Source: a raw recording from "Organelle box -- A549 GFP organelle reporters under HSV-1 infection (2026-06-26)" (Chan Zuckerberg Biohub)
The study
Live A549 human lung adenocarcinoma cells, each well carrying one GFP-tagged organelle marker, are left uninfected or infected with mCherry-tagged herpes simplex virus 1 at MOI 3, and imaged by spinning-disk confocal every 3 h.

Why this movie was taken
It is one of 9 uninfected control fields (well A4) for the ACTB marker, to compare with 32 infected fields (wells B4, C4). Fields of one well may overlap and are not independent replicates; nobody chose this one for what it shows. Four panels of one field: top left, GFP-tagged ACTB (actin cytoskeleton marker), maximum projection that may not span the cells' whole depth; top right, label-free phase, one plane; bottom left, the virus's mCherry channel, one plane (no virus was added here); bottom right, Hoechst (DNA), one plane, so nuclei outside that plane may look dim or blurred. Seven frames, at 0, 3, 6, 9, 12, 15 and 18 h after virus was added to the infected wells; 0.352 µm per pixel. Cells can move, divide or detach unseen between frames. Fluorescence is shown with fixed contrast and gamma 0.7, and bright parts can saturate; bleaching, drift and focus are not corrected.

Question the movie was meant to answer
How do the actin marker, cell shape, cell number and nuclei look over 18 h without virus, as a baseline for the infected wells?

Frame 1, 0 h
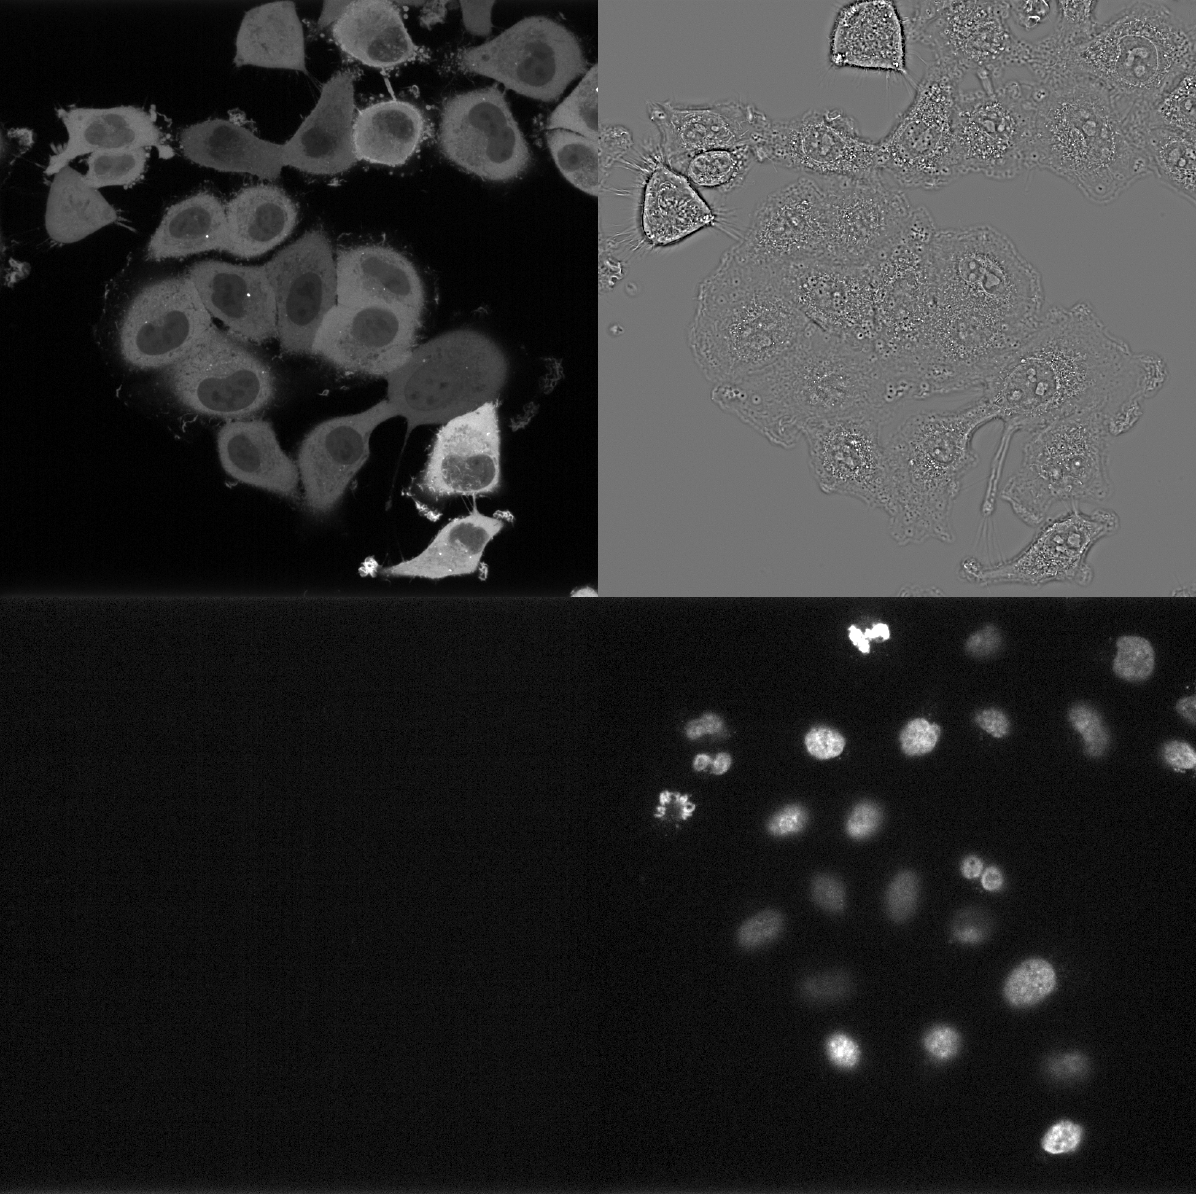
These are A549 lung adenocarcinoma cells, an epithelial line that grows in flat, loosely joined islands. Their β-actin cycles between soluble monomers and filaments, which build the cortex, push out lamellipodia and ruffles, and reshape the cell for division. Herpes simplex virus is known to disturb cell shape, adhesion and nuclear organisation, so these uninfected cells show how much change growth and migration alone produce over 18 h.

At the start the culture is healthy and proliferating. About two dozen cells form a spread island with neighbouring groups and open space to grow into. Most ACTB-GFP signal is diffuse in the cytoplasm and lower in nuclei, probably a large soluble pool, and few stress fibres are resolved. It concentrates in ruffle-like structures at free margins, most strongly around the two bright cells at the island's lower edge. Brightness differs several-fold between cells, which probably reflects reporter expression more than actin content.

Two cells are in mitosis: their chromatin is condensed, one in a prometaphase-like ring, and GFP fills them without a nuclear gap, as expected once the nuclear envelope breaks down. Both are compact and refractile, and thin retraction fibres anchor the ring-bearing cell. Two small upper-left cells with compact, lobed nuclei press together along a visible seam and are probably recent sisters. One central cell shows two round Hoechst masses inside a single GFP-poor nucleus, so it probably has one lobed nucleus cut by the imaging plane. The mCherry channel is empty, as expected without virus.

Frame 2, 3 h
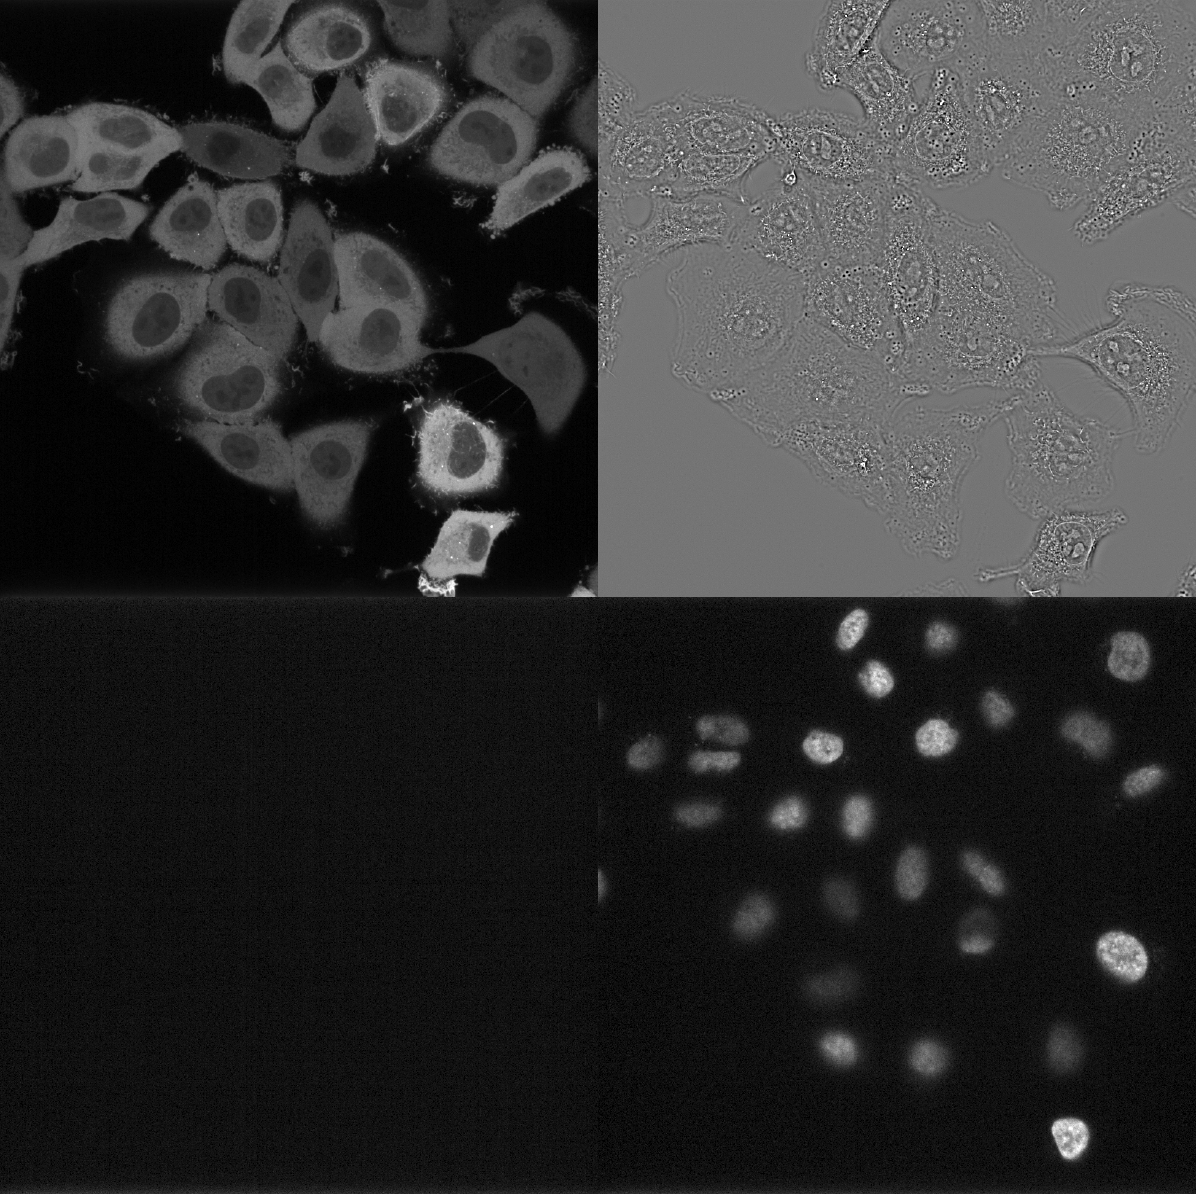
The cells are completing division and spreading into open space, and the share of the field without cells falls from about 38 to 30%. The uppermost mitotic cell has been replaced by two adjoining cells of similar ACTB-GFP brightness, each with a single decondensed nucleus dark to GFP, so mitotic exit and respreading took under 3 h. The ring-bearing cell has probably divided too, since flat cells with interphase nuclei now occupy its area, but entry from outside the field makes its daughters uncertain.

The large dim cell shows how loosely this epithelium holds together. It released its lower neighbour and its nucleus moved about 34 µm outward, trailing a narrow tether to the island and fine retraction fibres. A ruffled margin lies on its outer side, consistent with actin-driven protrusion in front and slower detachment behind. The lower bright cell now concentrates its ruffles at one edge rather than several corners, perhaps repolarising.

mCherry remains empty.

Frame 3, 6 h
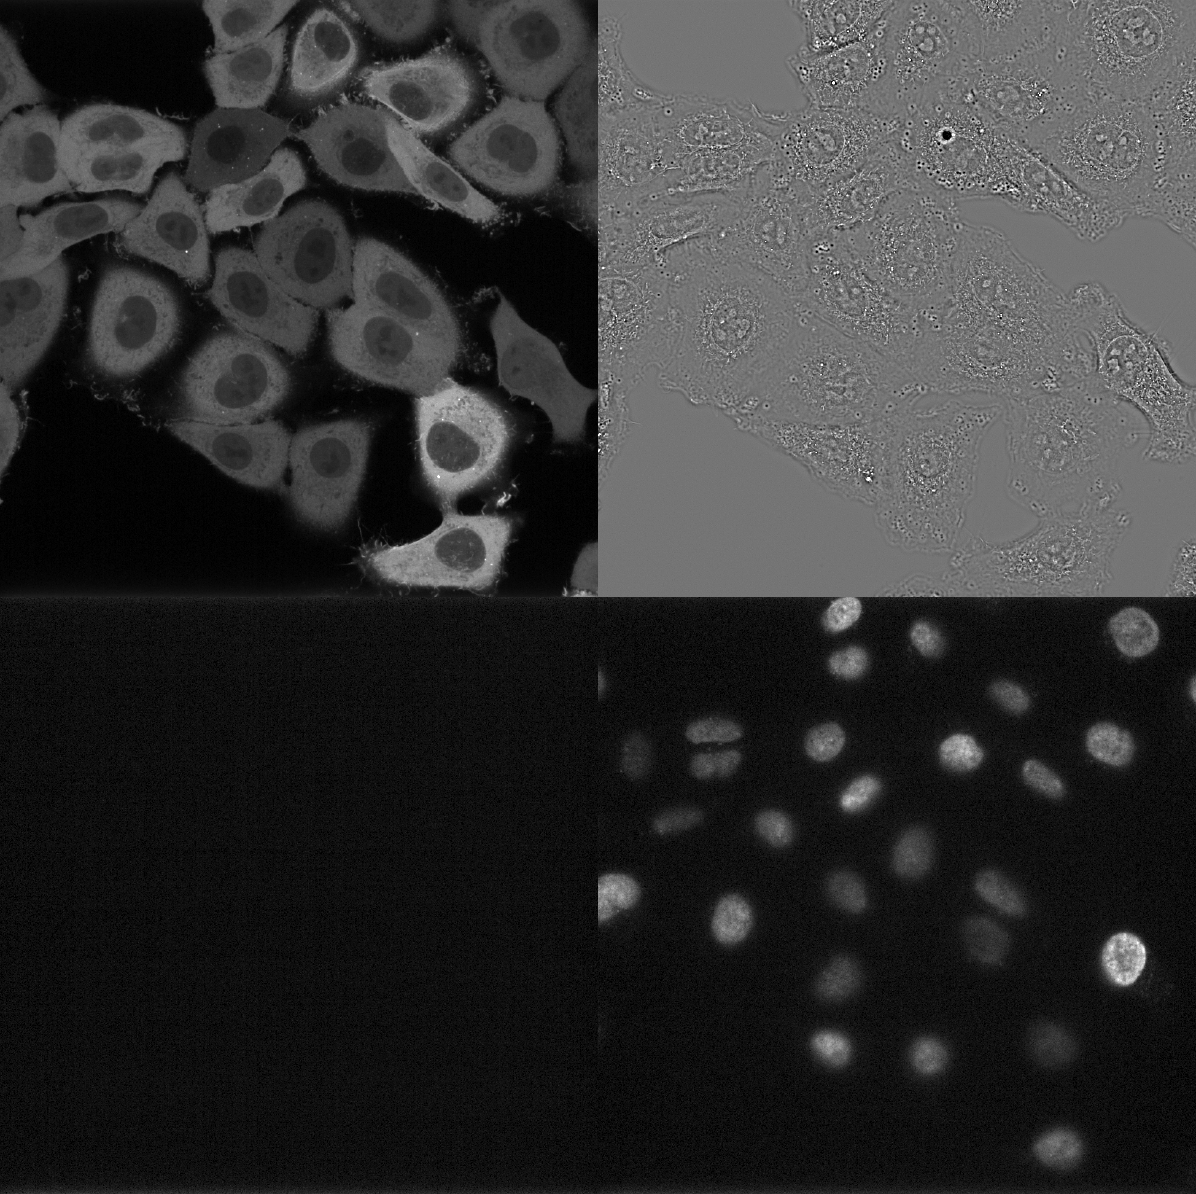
The island is rearranging by migration rather than division, with cells leaving and rejoining contacts. No nucleus has condensed mitotic chromatin at 6 h, though a short division could fall between frames. The large dim cell has lost its tether and most of its retraction fibres, yet its nucleus has hardly moved. It has narrowed into a spindle, so release of the rear was probably followed by contraction rather than faster travel.

The two bright cells are gaining contacts: the upper one now abuts the island, and a short bridge joins it to the lower. The lower cell has lost its intense ruffle and spread sideways, ending in a spiky, filopodia-like tip. Its nucleus looks broader and dimmer, consistent with flattening, though focus could contribute. On the opposite flank, a bright elongated cell now lies against the island, probably the free cell seen there at 3 h, about 36 µm away.

The two upper-left cells that pressed together at 0 h now share one outline around two nuclei, with no visible boundary. They may have become one binucleate cell, although closely overlapped neighbours could look alike. mCherry remains empty.

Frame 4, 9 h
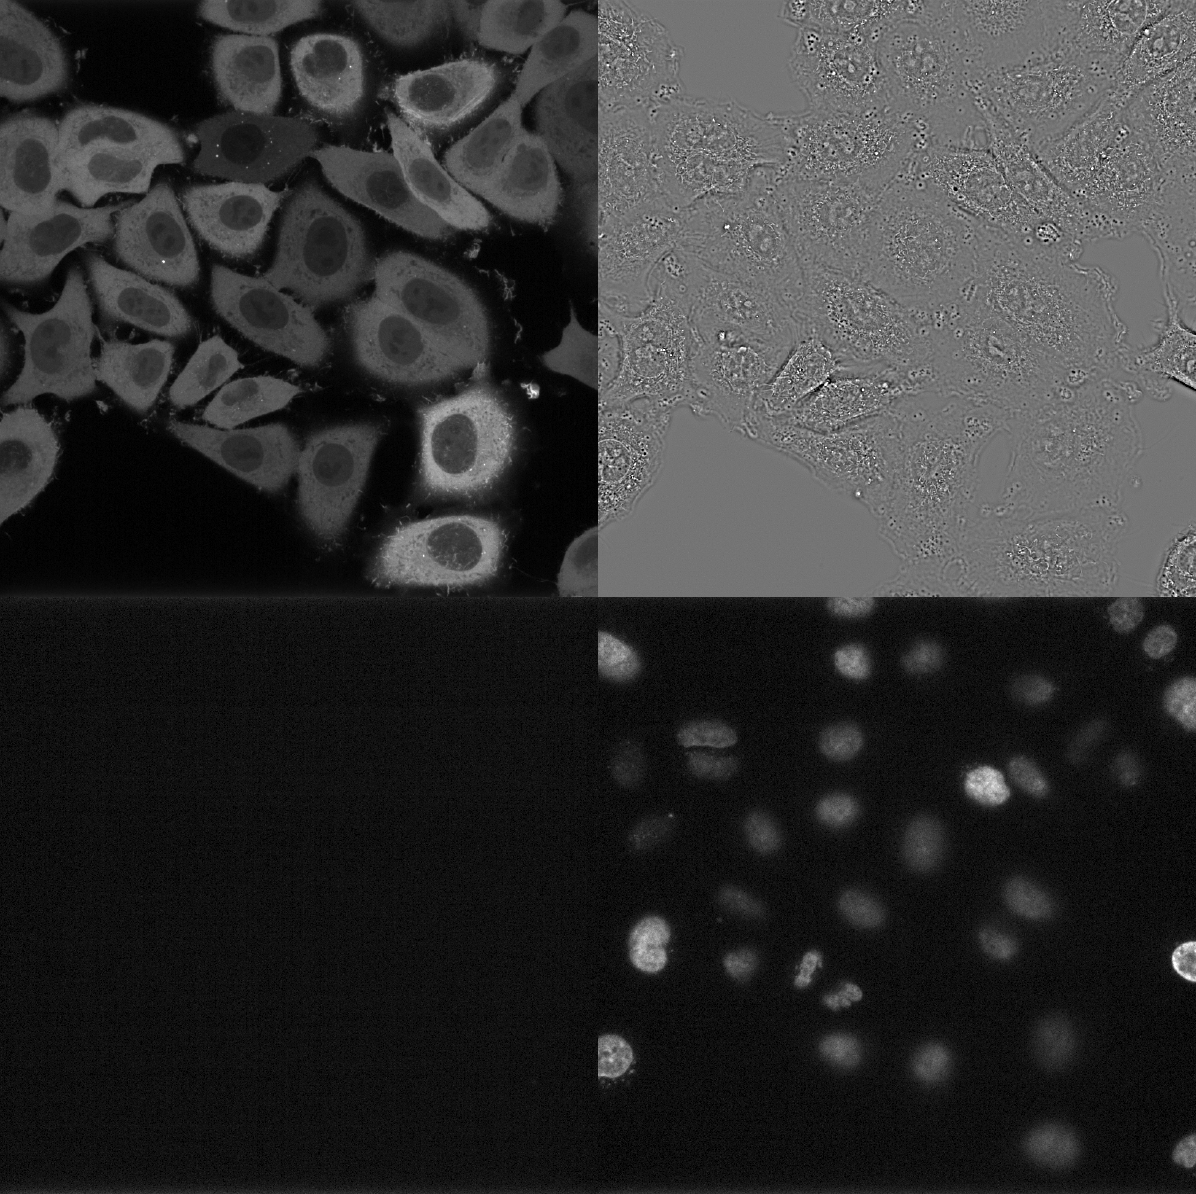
The island has returned to proliferation, and its cells divide without leaving the sheet. Two neighbouring cells near its lower-left margin have been replaced by four smaller, separately outlined ones of similar ACTB-GFP brightness. The lower pair probably finished mitosis most recently: their chromatin is still compact and lobed and their edges refractile, yet GFP is already partly excluded from the nuclei, so the envelopes have probably reformed. The upper pair has rounder, decondensed nuclei and has respread further. Toward the upper right, two more large cells each give way to two smaller ones, probably further divisions, though migration could contribute. Other cells have entered from outside the field, so not all the rise in number is division.

The large dim cell has moved roughly 25 µm further outward, leaving thin membrane trails, and now straddles the edge of the field; its earlier narrowing may have preceded this advance. The bridge between the bright cells is gone, and the lower one has lost its spiky tip and become oval. The binucleate candidate at the upper left still shows no boundary, supporting that reading. mCherry remains empty.

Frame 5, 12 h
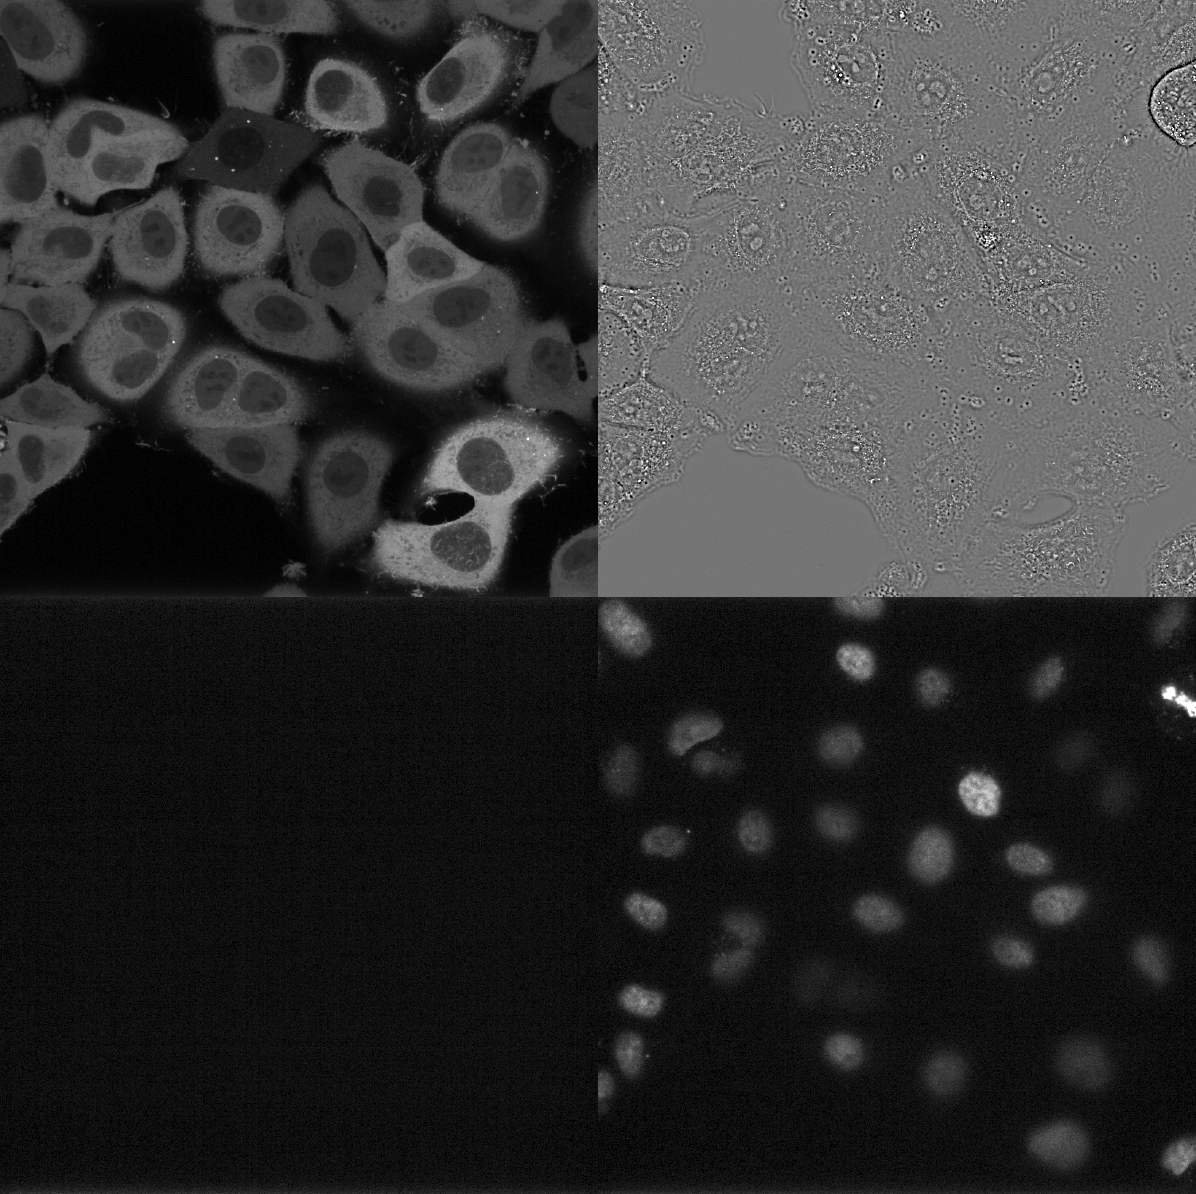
The new sisters are respreading as others divide, but the two lower-left pairs no longer look like separate cells. Each pair now forms one rounded outline around two nuclei, and no dark gap or seam divides the ACTB-GFP between them, whereas the upper-right sister pair keeps a visible line between its cells. Late furrow regression could have rejoined the lower-left sisters into two binucleate cells, although overlapping neighbours could also hide a boundary. The later-dividing pair's compact, lobed chromatin has expanded into broad, round nuclei, showing decondensation within 3 h. Nearby, one cell with a large nucleus is replaced by two smaller cells of similar ACTB-GFP brightness, probably another division. At the upper-right edge, a rounded, refractile cell contains condensed, plate-like chromatin, so it is in mitosis.

The two bright cells now share a broad contact around a residual gap, probably because lamellipodia met and adhered on one side first. Fine GFP strands across the lower one's nucleus could be surface folds in the projection as easily as nuclear actin. The bright elongated cell has moved about 29 µm, wedged between neighbours and become polygonal. A dim cell now lies where the large dim cell was heading, but its smaller, fainter nucleus excludes GFP far more clearly, so it may be a different cell or a daughter. mCherry remains empty.

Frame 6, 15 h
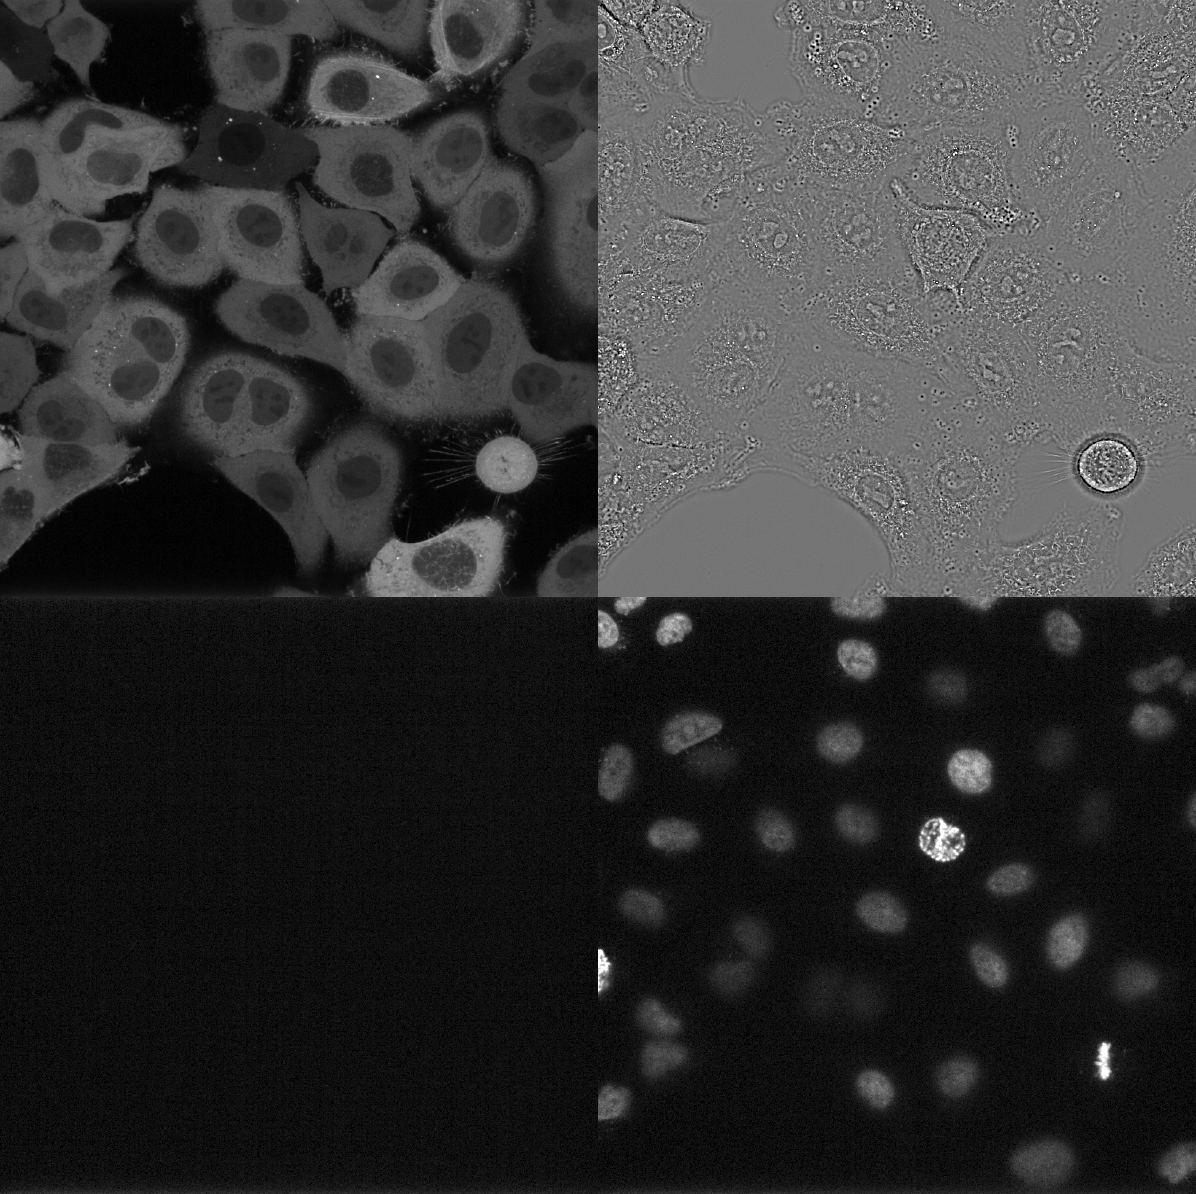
Several cells have entered mitosis, so even this calm, uninfected island transiently loses contacts and flat shapes. The upper bright cell has left its broad contact with the lower one and rounded into a sphere about 20 µm across. Its chromatin forms an edge-on metaphase plate, and ACTB-GFP fills the cell. Retraction fibres fan out on both flanks, roughly perpendicular to the plate and so along the expected spindle axis; in HeLa cells, cortex rich in such fibres draws the spindle axis toward it [PMC4910015].

A large-nucleus cell inside the island is at an earlier stage, probably late prophase: its chromatin is condensed into clumps and ACTB-GFP has begun to fill its nucleus, as if the envelope is starting to open. Its cell body has become angular and its edges have drawn back, opening gaps beside its neighbours. A rounded cell at the left margin also contains condensed chromatin. The mitotic cell at the upper right has gone, probably divided.

The upper-right sister pair has separated into two clearly bounded cells, but the two lower-left doublets still share smooth outlines without a boundary, which favours failed cytokinesis. A caution comes from the island's centre: two overlapped cells that looked almost fused at 6–9 h are now clearly separate and differ in brightness. mCherry remains empty.

